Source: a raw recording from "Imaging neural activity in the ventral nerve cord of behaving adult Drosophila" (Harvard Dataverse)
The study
The authors open the dorsal thorax of adult flies, removing flight muscle and part of the gut, so that the nerve cord and neck connective can be imaged by two-photon microscopy while the tethered fly moves its legs on a spherical treadmill.

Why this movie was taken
It is one whole trial of many, collected to assess the functional properties of Moonwalker Descending Neurons (MDNs), whose artificial activation was already known to make flies walk backwards but whose native activity was unknown. The MDN-1 split-GAL4 line drives GCaMP6s (cyan, calcium) and tdTomato (red, activity-independent); white means both. Left: x-z cross-section of the neck connective, 0.145 µm/px horizontally, depth vertical (scale unknown). Spots are cut axons, not individually identified; some may be other axons, and the fly's left and right are unrecorded. Cyan rising relative to red reports calcium; changes shared by both suggest tissue motion, which is uncorrected. Right: simultaneous infrared side view; yellow is a computed tint marking pixels that moved. It is black where video is missing (video covers 0.8-245.4 s). 300 frames, 0.821 s apart, 0-245.4 s; left images are smoothed means of 2 scans. Steps and walking direction are not resolved. No air puff was detected; there is no control group.

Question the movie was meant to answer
Does calcium in these axons change during spontaneous behaviour, and how does any change relate to the fly's movements?

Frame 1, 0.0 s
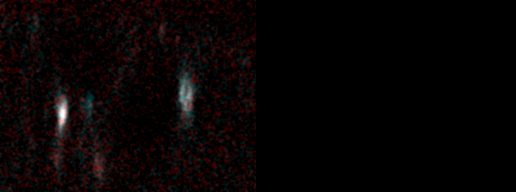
Moonwalker descending neurons carry commands from brain to leg circuits: in other work, two pairs per fly have brain cell bodies and send axons through the neck connective into the ventral nerve cord, and forcing them to fire makes the fly walk backward. This trial asks what such axons do when the fly chooses its own actions. Spikes let calcium into the axon through voltage-gated channels, and GCaMP6s brightens as it binds that calcium, fading over roughly a second or more, so bursts should register but single spikes or steps will not. tdTomato in the same axons reports only how much axon lies in the imaging plane.

At the start, a few axons cross this section of connective. One compact profile carries strong signal from both proteins; on the opposite side a broader, partly hollow profile leans toward GCaMP and could be one axon or two pressed together. A faint GCaMP-weighted profile lies beside the compact one, with a weak, tdTomato-weighted one deeper. Their stretch in depth probably reflects poor axial resolution. These differences may reflect expression as much as calcium, so one frame gives only a starting level, not evidence of activity. The fly's behaviour is unknown because video has not begun.

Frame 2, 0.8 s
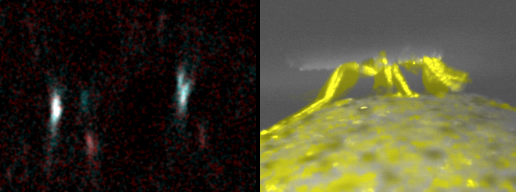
The fly is already active when video begins: its legs are moving and the treadmill surface is moving beneath them, so it is probably walking, though in which direction can't be told. Leg and body muscles strain the thorax, and that strain can reach the exposed connective. Fittingly, all the axon profiles shift together, by just under 1 µm sideways and also toward shallower depth, as a tissue carried as one piece would.

The deeper tdTomato-weighted profile strengthens and a similar faint one emerges on the opposite side, with little GCaMP in either. Calcium cannot brighten tdTomato, so these axons probably moved further into the imaged section. The broad profile looks narrower and somewhat more GCaMP-weighted, which might be a small calcium rise, but its changed shape makes motion just as plausible. The compact axon stays strong in both proteins. No clear calcium response therefore accompanies this movement yet, and without earlier video there is no resting state to compare.

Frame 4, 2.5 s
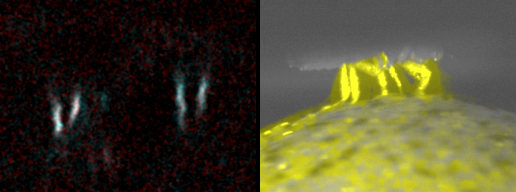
The fly keeps moving its legs vigorously, and the strain now carries the connective several micrometres within a single imaging cycle. At 1.6 s, axons on both sides bend in the same zigzag at similar depths; separate axons would not reshape together, so the whole tissue probably swung sideways as the scan passed through it. By 2.5 s each side shows two slim profiles about 3 µm apart, tilted in matching ways. That fits the expected two MDN axons per side, but each image averages two scans, so one profile caught in two positions is the likelier reading. The broad profile's hollow look earlier may have had the same cause.

The treadmill surface looks sharper at 1.6 s and blurs again by 2.5 s, suggesting its movement briefly slowed. GCaMP and tdTomato weaken together in the split profiles, with no sustained GCaMP gain. Calcium may be steady, but motion this large could hide a modest change.

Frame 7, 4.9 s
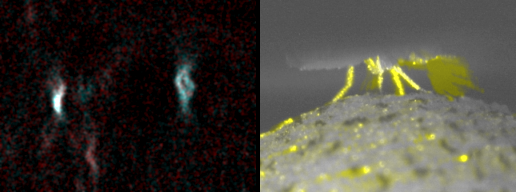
The fly's walking-like movement eases: the treadmill surface sharpens and loses most of its motion tint by 4.9 s. Several legs look planted, but the limbs at one end of the body still sweep in a wide fan, so the fly has changed action, perhaps to grooming, and has not come to rest.

The connective settles too. Axons on both sides still fork in matching ways at 3.3 s and remain distorted at 4.1 s, then the compact axon closes into one profile as the treadmill slows. This supports the reading of single axons caught in two positions by body strain. The broad profile, however, stays hollow beside an unsplit neighbour, so motion alone explains its shape less well than I suggested; two adjacent axons remain possible.

GCaMP and tdTomato recover together in the compact axon, as expected from steadier tissue, giving no clear calcium change with the slowing. The deeper tdTomato-weighted profile strengthens without matching GCaMP, probably as more of it enters the section.

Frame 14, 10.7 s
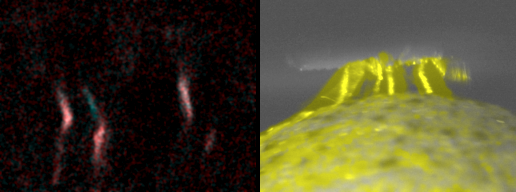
Calcium probably falls in both main axons as the fly goes back to walking-like movement. The sweeping limbs return to the treadmill at 5.7-6.6 s and the treadmill is moving strongly by 9.0 s. Both axons are still rich in GCaMP at 6.6 s, then turn tdTomato-weighted by 8.2-9.0 s and stay so, a pace compatible with slow GCaMP6s decay once spiking drops. Motion still splits and bends the axons, but it should dim both proteins together, and the small GCaMP-weighted neighbour persists, so GCaMP detection has not failed.

My earlier "no clear response" therefore needs revising: the starting level was probably raised calcium, not just strong expression. Movement alone doesn't set it, since the axons were GCaMP-rich during the first bout too. Direction or type of action could differ, but neither is resolved.

The broad profile closes to a single slim one at 5.7 s and again at 10.7 s, so its hollow look needn't mean two separate axons, although two touching axons would look the same.

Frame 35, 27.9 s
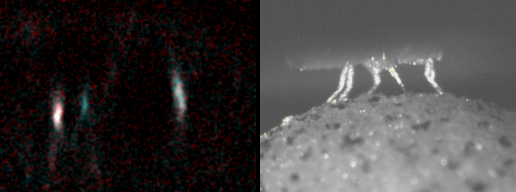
Calcium in both main axons probably rises and falls while the fly keeps walking, then climbs again just as it stops, so leg movement alone cannot be what sets it. The legs and treadmill stay in motion from 10.7 to 24.6 s, yet GCaMP gains on tdTomato from 13.1 s, peaks at 14.8 s, holds near balance with a smaller rise at 19.7 s and gives way to tdTomato by 22.2 s. The deeper axon stays tdTomato-weighted at 19.7 s, arguing against a general shift in GCaMP detection. The parallel change suggests shared drive from the brain, although electrical coupling can also make the four MDNs fire together (PMC13001486).

By 25.4 s both axons are strongly tdTomato-weighted. GCaMP relative to tdTomato then doubles within about 1.6 s, starting at 26.2 s while the treadmill still turns, and by 27.1-27.9 s the fly stands nearly still with both axons near balance, the partner richer. The rise therefore accompanies or slightly leads the stop. A few backward steps beforehand would fit, but direction isn't resolved. Each main axon is now one slim profile, so body motion probably caused the earlier splitting.

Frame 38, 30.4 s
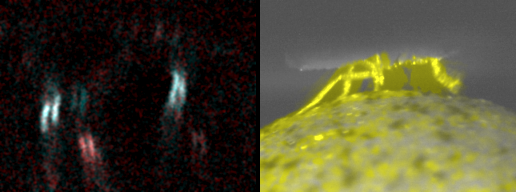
Calcium probably keeps climbing in both main axons as the fly breaks from standing into vigorous movement. Both are near balance while the legs stay planted, and the compact axon has gained GCaMP by 28.7 s with the fly still motionless. At 29.5 s legs and treadmill move strongly and both axons become brighter and GCaMP-weighted; by 30.4 s GCaMP relative to tdTomato is about 1.4 times its level at 27.9 s. Because the climb had already begun around the stop, movement onset adds to the rise and probably didn't trigger it, though one imaging step is too close to the timing limit to show that these axons start the action.

Tissue motion returns too, yet the deeper axons regain tdTomato without matching GCaMP, so a general shift in detection is unlikely. At 30.4 s the main axons, their faint neighbour and the deeper axons all double with similar spacing, strengthening the reading of one profile in two positions.

Shared drive around a change of action, possibly into backward steps, would fit, though calcium fell during an earlier return to walking and direction is unresolved.

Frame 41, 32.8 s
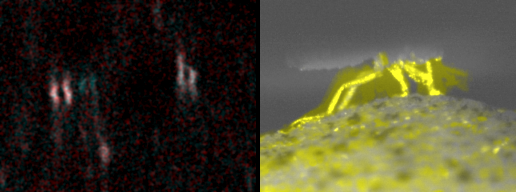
Calcium probably falls again in both main axons while the fly keeps moving, so the rise at movement onset looks brief rather than sustained through the bout. GCaMP clearly dominates at 30.4 s, is nearly matched by tdTomato at 31.2 s, and by 32.8 s the compact axon is tdTomato-weighted and its partner roughly balanced. This decline over about 2 s fits GCaMP6s decay after spiking slows.

Tissue motion splits and dims the axons too, but the faint neighbour stays GCaMP-weighted and the deeper axon becomes less tdTomato-weighted, so a general detection loss is unlikely. At 32.0 s both sides split by similarly large distances; one copy of the compact axon may overlap its GCaMP-rich neighbour, making that moment's balance less reliable.

The legs remain active and change posture, but the treadmill seems to slow by 32.8 s, after GCaMP began falling. A short descending command at the start of an action, or during a few backward steps, would fit; direction remains unresolved.

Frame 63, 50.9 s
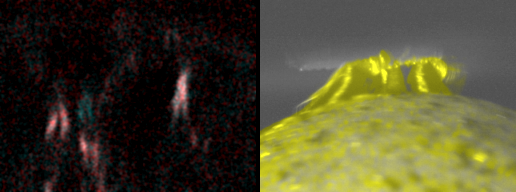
Calcium in both main axons probably stays low for many seconds of active leg movement, then rises briefly in both at once. Each is strongly tdTomato-weighted from 36.1 to 45.1 s while the legs keep working on a moving treadmill, the longest low-calcium stretch so far and good evidence that leg activity can proceed without detectable firing in these axons. By 47.6 s both are nearly balanced and brighter, and by 50.9 s both lean back toward tdTomato, as expected after a short burst followed by GCaMP6s decay.

Tissue motion is a poor explanation: at 47.6 s the deeper axon gains tdTomato without matching GCaMP, and the faint neighbour remains GCaMP-weighted throughout, although its overlap with a displaced copy of the compact axon blurs the reading at 45.1 s.

The treadmill blurs more at 47.6 s than at 45.1 s, so faster motion may accompany the burst, but similar blur at 36.1 s came with low calcium. Speed alone therefore seems insufficient; brief backward steps remain possible, with direction unresolved.

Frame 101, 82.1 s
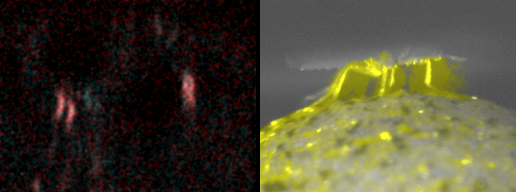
Calcium in both main axons probably stays low for much of this half-minute but rises twice in the middle, all while the fly keeps working its legs. Both are tdTomato-weighted at 55.8 s and strongly so by 65.7 s. GCaMP relative to tdTomato then more than doubles by 67.3 s, eases by 71.4 s, rises again by about half at 72.2-73.0 s, and sinks to its lowest by 79.6 s. A partial gain at 81.3 s has faded by 82.1 s. The axons split widely at 67.3 s but are single at 73.0 s, so strain doesn't explain both rises, and the neighbour keeps its GCaMP weighting, arguing against detection loss.

The second rise comes as the treadmill briefly slows at 72.2 s, like the one around the earlier stop, but another slowing at 78.8 s finds calcium near its lowest, so slowing doesn't guarantee firing.

At 55.8 s both axons smear sideways in the same direction while the treadmill is sharp, so the fly can strain its connective without spinning the ball fast, perhaps by shifting posture. Forward walking without MDN drive, broken by brief backward steps, would fit, but direction remains unresolved.

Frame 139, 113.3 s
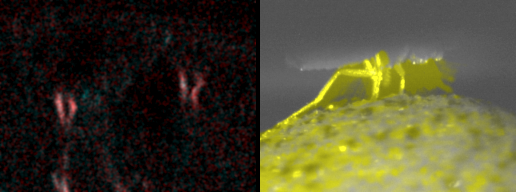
Calcium in both main axons probably bursts twice in this half-minute, while the fly keeps its legs moving. Both axons are strongly tdTomato-weighted at 84.5 s, nearly balanced by 85.4-86.2 s, and back to strongly tdTomato-weighted by 89.5 s; smaller rises follow near 91 and 94 s before both sink by 100 s. Then GCaMP relative to tdTomato triples within about 1.6 s: at 102.6 s GCaMP dominates the partner axon and the compact axon is intensely bright in both proteins. By 105.9 s both lean to tdTomato, strongly so by 107.5 s and still at 113.3 s. Short bursts followed by GCaMP6s decay fit.

Tissue motion may help brighten the compact axon, whose tdTomato also rises, but it cannot easily explain the partner's switch while a deeper axon stays tdTomato-weighted. The GCaMP-weighted neighbour doubles alongside the compact axon at 108.3 s, again favouring profiles displaced by strain.

The first burst follows a brief slowing of the treadmill at 84.5 s, whereas no slowing surrounds the second, so these axons can be recruited without a pause. Shared brain drive for brief backward steps remains a guess, with direction unresolved.

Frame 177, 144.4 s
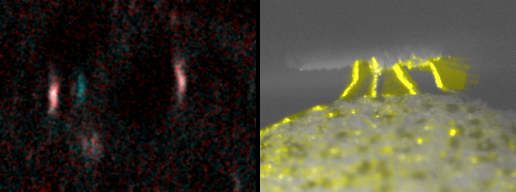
Calcium in both main axons probably stays low at first, then rises in several steps and largely falls back, while the fly keeps its legs moving. Both are strongly tdTomato-weighted until 124 s. GCaMP then gains at 124.7 s and again at 128.9-129.7 s and 133.0 s, slipping back between, and after a dip at 135.4 s it climbs to match tdTomato on both sides at 138.7-139.5 s. By 144.4 s both lean back to tdTomato. This looks like several bursts whose GCaMP6s signals partly overlap, not one slow build-up.

Detection bias is unlikely, because the deeper axon stays tdTomato-weighted at 139.5 s. At 128.9 s both axons and the GCaMP-weighted neighbour double; in each main axon the same-side copy is richer in GCaMP. If the copies are successive positions of one profile, calcium may be changing between the two scans.

The treadmill streaks fastest at 133.8 s but is slower at the calcium peak, again arguing against a simple speed signal. Shared drive for backward steps remains possible, with direction unresolved.

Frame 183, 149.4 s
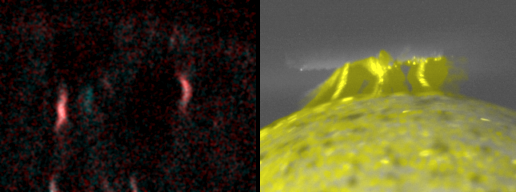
Calcium in both main axons probably finishes falling while the fly keeps moving vigorously. Each is still only mildly tdTomato-weighted at 144.4-146.1 s, then GCaMP drops away and both are strongly tdTomato-weighted by 148.6-149.4 s. This gradual decline over a few seconds fits GCaMP6s decay after firing slows, rather than an abrupt loss of signal. The deeper profiles at 149.4 s are about as tdTomato-weighted as before and the neighbour keeps its GCaMP weighting, though dimmer, so detection loss is unlikely.

The legs reposition throughout, and the treadmill alternates between blurred (145.3, 147.7, 149.4 s) and sharper moments, yet calcium simply declines, so it does not follow these changes in speed.

Body strain again splits the compact axon and its neighbour together at 145.3 and 147.7 s, then both close into single profiles, supporting the reading of one profile in two positions. The deeper axons come and go most, probably as tissue shifts in depth. Any link to backward steps remains unresolved.

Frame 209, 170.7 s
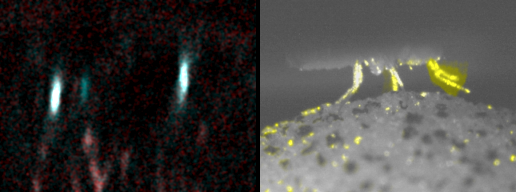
Calcium in both main axons probably rises and falls repeatedly, then reaches one of its strongest levels just before the fly stops turning the treadmill. GCaMP nearly matches or exceeds tdTomato at 152.7 s, most clearly in the partner, and clearly exceeds it in both at 158.4-159.2 s; both axons then swing to tdTomato-weighted, strongly in the compact one, by 166.6-167.4 s. From there the balance climbs through 168.3-169.1 s, and GCaMP dominates both by 169.9 s, more than a threefold gain in about 3 s, and still at 170.7 s. Steadier tissue can sharpen the axons, but it doesn't explain the changed balance, and deeper profiles remain tdTomato-weighted.

The treadmill is still turning at 169.9 s and nearly still only at 170.7 s, when several legs look planted and limbs at one end sweep, perhaps grooming. The rise therefore starts before the stop and cannot simply result from standing. These axons might help bring forward walking to a halt, or drive a few backward steps before it; direction isn't resolved. Fast treadmill motion at 163.3 s came with declining calcium, so speed alone doesn't explain the surge.

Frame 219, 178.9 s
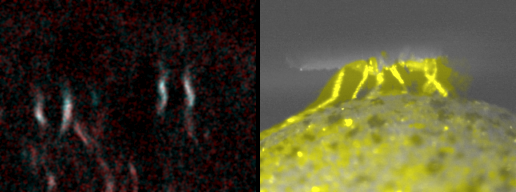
Calcium in both main axons probably stays high while the fly stands, then declines before it moves off again, so these axons can be active without visible leg movement. GCaMP still dominates both at 172.4-173.2 s with the legs planted, and through 174.8 s. By 176.5-177.3 s the compact axon is near balance or mildly tdTomato-weighted and its partner near balance. Lingering GCaMP6s signal may contribute, but so little loss over about 4 s suggests that some firing continued.

Limbs at one end sweep again at 174.0-174.8 s, perhaps grooming, yet no new surge follows and calcium drops by 175.6 s, so this action probably didn't drive the peak. The deeper axons stay tdTomato-weighted and the neighbour GCaMP-weighted throughout, arguing against detection change.

At 178.9 s legs and treadmill move vigorously, and both axons split by a similar 4 µm, as body strain would produce. GCaMP may recover slightly, but there is no surge like the one at 29.5 s, so movement onset alone doesn't reliably recruit these axons. A command to stop or retreat remains a guess.

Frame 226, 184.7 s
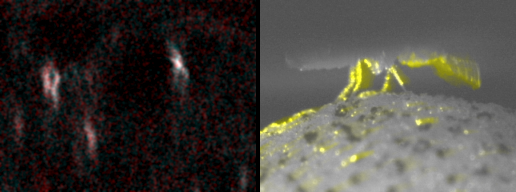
Calcium probably drifts down in the compact axon while its partner holds near an intermediate level, as the fly walks and then stops again. The compact axon is nearly balanced between GCaMP and tdTomato at 179.7-180.6 s, mildly tdTomato-weighted from 182.2 s and more clearly so by 184.7 s; the partner stays close to balance. The difference between sides is small and could reflect expression or slower decay rather than separate drive.

The treadmill streaks at 179.7 and 182.2-183.0 s and slows between, with no matching GCaMP swing. By 184.7 s it is almost still, several legs look planted and limbs at one end sweep, much as at 170.7 s, yet no GCaMP surge appears. Stopping with this limb action therefore doesn't reliably bring high calcium, although a delayed rise remains possible.

Main and deeper axons shift shallower together at this stop, probably because the posture change strains the connective. The main axons remain distorted, so limb motion alone may be enough to move this tissue.

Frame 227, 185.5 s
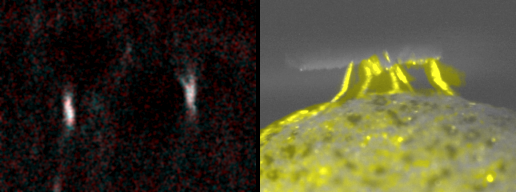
The fly puts its legs back to work and the treadmill moves again, so this was only a brief pause, and calcium in the main axons shows at most a small gain as movement resumes. The limbs that were sweeping at one end return toward the ball. The compact axon goes from mildly tdTomato-weighted to nearly balanced, with tdTomato still stronger along its edges; its partner stays close to balance. The compact axon also closes from a hollow outline into one slim profile, which concentrates both proteins, so part of this apparent gain may be steadier tissue rather than firing. Neither axon shows a surge like the one at 29.5 s, again suggesting that restarting movement doesn't reliably recruit them.

Both main axons drop several micrometres sideways and deeper together, undoing the shallow shift at the stop. This supports posture and limb position as what displaces the connective. The deeper axons largely leave view with it, so they can't serve as a comparison here. Direction remains unresolved.

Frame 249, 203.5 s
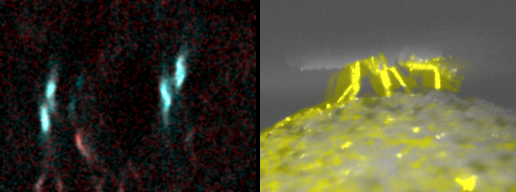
Calcium in both main axons probably rises twice while the fly keeps its legs moving, the second burst being the strongest so far. Both axons are tdTomato-weighted by 190.4 s, then GCaMP gains at 192.0 s as the treadmill briefly slows and outweighs tdTomato from 192.9 to 196.2 s. It slides back through near balance to tdTomato-weighted at 199.5-200.3 s, a fall consistent with GCaMP6s decay. GCaMP leads again by 201.1 s and peaks at 202.7 s, a gain of about 2.6-fold relative to tdTomato, and still dominates brightly on both sides at 203.5 s while a deeper axon remains tdTomato-weighted, so altered detection or tissue motion is a poor explanation.

The treadmill streaks at 197.8 s, when calcium is falling, and again at 202.7 s, at the peak, so speed alone fails to predict the bursts. Limbs sweep widely at 203.5 s, but similar sweeps came with lower calcium at 184.7 s.

Each main axon doubles at 194.5 and 203.5 s. The later spacing differs between sides, so rigid displacement is incomplete, though uneven strain could explain it. The paired bursts favour shared drive; backward steps remain a guess.

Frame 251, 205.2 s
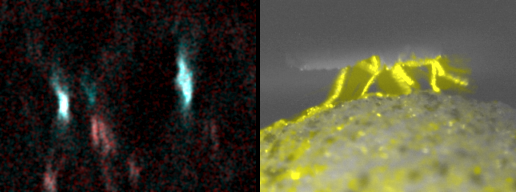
Calcium in both main axons probably stays high, perhaps just beginning to fall, as the fly keeps repositioning its legs. GCaMP still outweighs tdTomato on both sides at 205.2 s, though less purely than at 203.5 s. The compact axon's core is now bright in both proteins, partly because its two copies have closed into one profile that concentrates them, so its balance is best read from its GCaMP-rich edges. After the onset burst, tdTomato had nearly matched GCaMP within about 0.8 s; holding for 1.7 s here suggests firing continued past 203.5 s, although slow GCaMP6s decay could contribute.

The treadmill surface sharpens by 205.2 s, so its motion probably slows without a matching loss of calcium.

The deeper tdTomato-weighted axon fades at 204.4 s, then returns doubled while the main axons are single. Strain striking as the scan passed that depth could do this, but two adjacent axons remain possible there.

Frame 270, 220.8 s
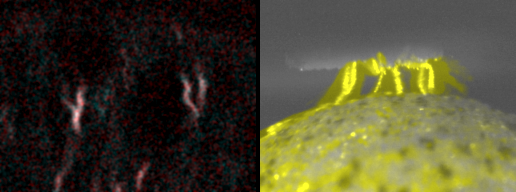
Calcium in both main axons probably falls even as the treadmill briefly slows, then rises again as the fly comes to a stop and drops once it moves off. The high calcium at 205.2 s keeps declining while the treadmill is slow at 206.0-206.8 s, is near balance with tdTomato at 207.6 s, and both axons are tdTomato-weighted from 208.5 to 212.6 s. GCaMP recovers by 213.4 s as the treadmill slows again, and outweighs tdTomato on both sides at 215.9-216.7 s, around a momentary stand with the legs planted. Steadier tissue would sharpen both proteins but not favour GCaMP, although the deeper axons are too faint at the peak to serve as a good comparison.

By 218.3 s legs and treadmill move vigorously and calcium is declining; at 220.8 s both axons are tdTomato-weighted. They also fork with similar spacing, as shared strain would produce.

High calcium while standing recalls 170.7-173.2 s, and the gain again begins before the stop is complete, but slowing at 206 s came with falling calcium. A halting signal, or backward steps just before the stop, are both guesses.

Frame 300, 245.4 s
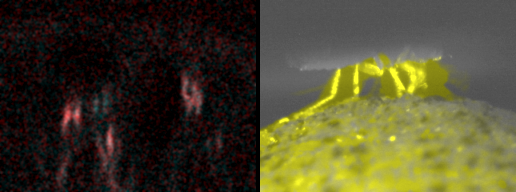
Calcium in both main axons probably rises twice more before the trial ends, once as the fly stands and once during vigorous walking-like movement. At 224.9 s the legs are planted and the treadmill is nearly still, yet GCaMP has almost doubled relative to tdTomato since 223.2 s and roughly matches or slightly exceeds it on both sides. A deeper axon stays tdTomato-weighted through this stand, supplying the comparison missing at 215.9 s and strengthening the case for real calcium during pauses.

Once the legs move again, both axons lean toward tdTomato by 229.9 s. At 236.4-237.2 s, as the treadmill streaks, GCaMP dominates the partner and about matches tdTomato in the compact axon. Both are tdTomato-weighted by 241.3 s, strongly so at 245.4 s, with the legs still working.

Across the trial, then, calcium changes spontaneously and in parallel on both sides, suggesting shared drive or electrical coupling. It tends to be higher when the fly is nearly still, and several rises begin just before or at a stop, but others come in uninterrupted movement, so pausing isn't required. Brief backward steps, some ending in a stop, could unite these bursts; unresolved direction leaves that untested.

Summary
Moonwalker descending neurons link the brain to leg circuits. Their spikes admit calcium, which GCaMP6s reports over seconds, while tdTomato tracks how much axon is in the section. The two main profiles, one on each side, could each be one axon or an unresolved pair, since a fly has four MDNs. They began rich in GCaMP and lost it by 8-9 s. They then rose and fell together almost perfectly, with peaks near 14.8, 30.4, 47.6, 67.3, 73.0, 85.4, 102.6, 139.5, 152.7, 159, 169.9, 194.5, 202.7, 216.7, 225 and 236.4 s. Between bursts they were often tdTomato-weighted for many seconds while the legs kept moving (36-45, 54-66, 107-124, 245.4 s). Falls over a few seconds fit GCaMP6s decay after firing slows. Shared brain drive would explain the parallel changes, as would the electrical coupling that makes the four MDNs fire together in other work (PMC13001486). Body strain repeatedly displaced and split the profiles by about 2-5 µm, but deeper profiles stayed tdTomato-weighted and did not follow the bursts, so motion alone is a poor explanation.

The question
Partly answered. Calcium in the two main axons probably does change during spontaneous behaviour: compare their GCaMP-rich state at 30.4, 169.9 and 202.7 s with 113.3 and 245.4 s. Leg activity is not sufficient (36.1-45.1 s) and not necessary (172.4-173.2, 224.9 s). Calcium tends to be higher when the fly is nearly still, with GCaMP relative to tdTomato averaging about 1.7 times its level at other times, and another trial of this fly leans the same way. Several rises began before or at a stop (26-27, 168-170, 213-216 s), so standing need not cause them; the climb to 30.4 s also began before movement resumed. The link is loose: the stops at 78.8 and 184.7 s brought no immediate surge, calcium fell through a slowing at 206 s, and bursts at 102.6 and 236.4 s came without a pause. Backward walking remains untested because direction is unresolved. Axon identity is unconfirmed, uncorrected motion limits small changes, and a single fly can't establish a rule.

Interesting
1. The faint neighbour of the compact axon stays GCaMP-weighted while the main axons swing, and its GCaMP doesn't follow theirs. It may be another cell type with little tdTomato or steady calcium. I'm fairly sure that it behaves differently, but not why. Tracing single labelled cells, then imaging this axon while activating the main pair, would test this.

2. The partner is slightly richer in GCaMP than the compact axon through most of the trial, which points to unequal expression; the gap briefly widens at moments such as 27.9, 201.9 and 237.2 s. Asymmetric MDN activity has been linked to turning in other work (PMC9605690), so side-specific drive is possible. Confidence is low. Motion-corrected, baseline-normalised ratios alongside ball rotation would separate these, with turns in both directions.

3. The connective seems to take a posture-dependent position: the main axons sit shallower when limbs sweep at 184.7 s, shifted by about 4 µm sideways, and return as the legs do at 185.5 s. Body mechanics could strain descending axons, though surgery may exaggerate it. The displacement is clear, the cause moderately so. Tracking leg joints against volumetric tdTomato position, and passively moving legs, would test it.

